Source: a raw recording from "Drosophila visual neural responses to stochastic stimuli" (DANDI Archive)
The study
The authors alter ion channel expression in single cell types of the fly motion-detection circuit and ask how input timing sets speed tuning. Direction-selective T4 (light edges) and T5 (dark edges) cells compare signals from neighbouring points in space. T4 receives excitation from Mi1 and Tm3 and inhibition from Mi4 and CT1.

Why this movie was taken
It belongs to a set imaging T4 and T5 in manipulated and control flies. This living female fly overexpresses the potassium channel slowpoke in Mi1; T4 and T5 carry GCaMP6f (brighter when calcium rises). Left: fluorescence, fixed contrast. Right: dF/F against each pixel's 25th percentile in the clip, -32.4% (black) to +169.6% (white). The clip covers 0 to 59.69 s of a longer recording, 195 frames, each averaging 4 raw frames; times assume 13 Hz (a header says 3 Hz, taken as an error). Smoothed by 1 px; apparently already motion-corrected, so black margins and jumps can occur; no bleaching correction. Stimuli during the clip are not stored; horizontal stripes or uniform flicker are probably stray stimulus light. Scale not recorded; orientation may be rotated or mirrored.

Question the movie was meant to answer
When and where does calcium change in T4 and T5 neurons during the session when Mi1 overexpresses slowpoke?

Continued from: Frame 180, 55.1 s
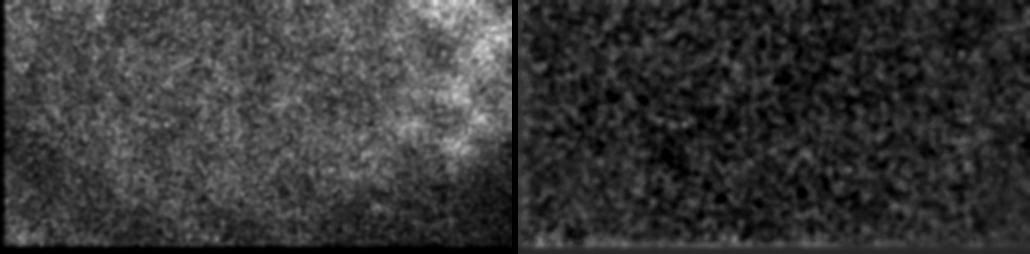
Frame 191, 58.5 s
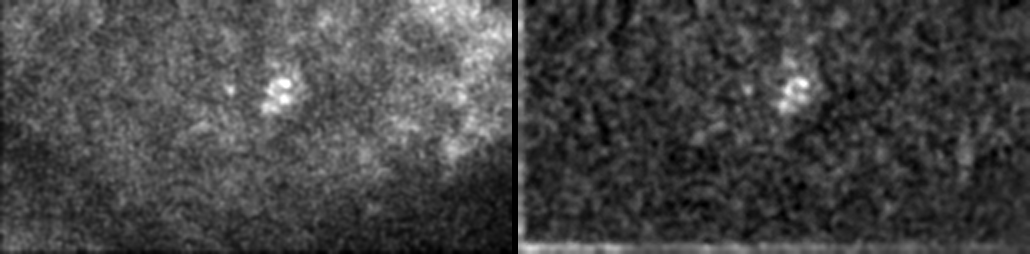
The deep T4/T5 terminals raise their calcium again after a quiet period of several seconds, while most of the population stays at rest. The site emerges at 55.7 s, strengthens through 56.6 s and remains bright to 58.5 s, at up to ten times its contrast just before. Calcium entry sustained or repeated over nearly three seconds could do this, whether driven by a stimulus or spontaneous.

The brain stays within about two percent of the imaged height of its usual position throughout, and the border pattern hardly changes, so neither sideways movement nor a clear focal shift accounts for the return. The site changes from a bent pair of lobes to short bars with a thin tail, a ring, an arc and then several spots. Neighbouring terminals of the group may be taking turns, with small changes of depth adding to the effect. The tail, seen only at 56.6 s, may be the neurite feeding these terminals.

A neighbouring patch nearer the densely labelled border appears at 56.9 s, returns at 57.8 s and is lost by 58.5 s. A smaller spot close to the deep site lasts from 57.8 to 58.5 s. Both are modest calcium candidates, perhaps terminals seeing part of the same stimulus.

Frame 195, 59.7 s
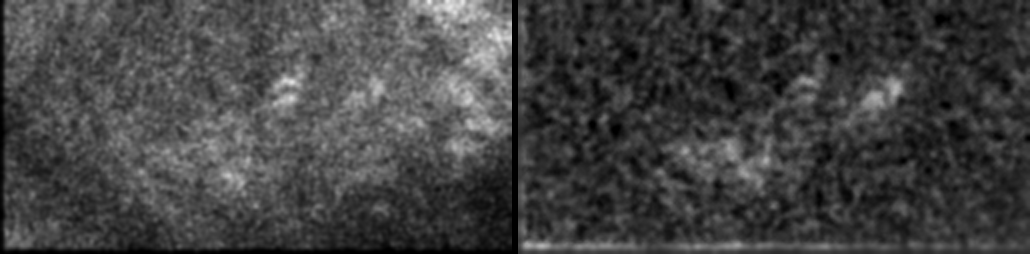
A group of T4 and/or T5 terminals near the lower edge of the neuropil fires a strong calcium response, probably to a light edge. A faint glow at 59.1 s is followed at 59.4 s by a branched cluster slightly deeper, at the top of the dF/F scale. By 59.7 s it has dropped to about a quarter, only a diffuse glow remains around it, and a new patch appears toward the densely labelled border, as if activity were passing to retinotopic neighbours. The deep site stays in place as two bars through 59.4 s, and the tissue stays within about two percent of the imaged height of its usual position, so movement does not explain the burst. The deep site then dims.

These are the same edge terminals that lit at 11.4, 23.7 and 47.1 s, matched to within about two percent of the imaged height once tissue shifts are allowed for. The episode at 34.5 to 35.1 s fills the gap, so responses recur about every 12 s. In five other flies recorded from the same point in their sessions, bursts come at similar times, and their background brightens again near 58 to 59 s. A recurring stimulus is therefore much likelier than body movement. Any effect of slowpoke in Mi1 remains untested without the stimulus record and matched controls.

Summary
T4 and T5 neurons compare contrast at neighbouring points in space. Mi1 supplies T4 but not T5 directly, so extra slowpoke in Mi1 should mainly alter the timing or strength of T4's input. The labelled processes, probably lobula plate terminals, stay near resting calcium for most of the minute. Five brief responses interrupt this, at 11.1 to 12.6 s, 23.4 to 24.3 s, 34.2 to 35.1 s, 46.2 to 47.4 s and 59.1 to 59.7 s, about 12 s apart. In each, neighbouring groups light one after another within tenths of a second, as terminals should when a stimulus crosses neighbouring receptive fields. One deep site instead brightens for seconds at a time from about 16.6 s, dims, and returns in the same place. The brain moves by a few percent of the imaged height during some responses, but far less than the activity travels. The earliest patches, at 0.3 to 1.8 s, were movement.

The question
Largely, for when and where; not for the effect of slowpoke. Calcium rises in small groups of processes rather than across the population. One group at the lower edge lights at 11.4, 23.7, 47.1 and 59.4 s in the same place once tissue shifts are allowed for. The wave at 11.4 to 12.6 s runs inward from that edge; the one at 34.2 to 35.1 s runs toward it while the tissue is almost still. The deep site is high for most of 24 to 32 s and in bouts at 33 to 34.5, 36 to 38, 39 to 41, 44 to 45, 46.8 to 49 and 56 to 59.4 s, with no relation to tissue shift. Five other flies recorded from the same point in their sessions, two with the same manipulation, respond at similar times, so a shared stimulus is the likely cause. Their background brightens near 8 to 10.5, 32 to 34 and 58 to 59 s and darkens near 22 to 25 and 46 to 48 s. If that is stray light, T4 probably leads the first, third and fifth responses and T5 the second and fourth, but the shared label cannot show it. Small depth shifts remain possible, and without stimulus times and matched controls the movie shows no effect of slowpoke.

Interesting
1. Responses recur about every 12 s and reuse the same edge terminals, while the deeper groups that join them differ. Alternating light and dark edges along overlapping paths could cause this, with T4 and T5 terminals lying side by side. Good confidence in the recurrence, moderate in the edges. Align the traces with the stimulus record, and label T4 and T5 separately.

2. The deep site stays silent for the first 16 s, then is active for seconds at a time on its own. Its contrast does not follow tissue shift or the match of the border pattern, which favours sustained or spontaneous calcium entry over focus. Moderate confidence. Record volumes in darkness and during stimuli, with a calcium-independent red marker.

3. Several groups fall to about a third of their peak within 0.3 s. Terminals in other flies usually fall to about half in that time and some to a quarter, so this is compatible with calcium clearing, although the fastest loss, at 34.8 s, is hard to explain by GCaMP6f alone. Moderate confidence. Record faster and compare decay in Mi1 slowpoke and control flies.

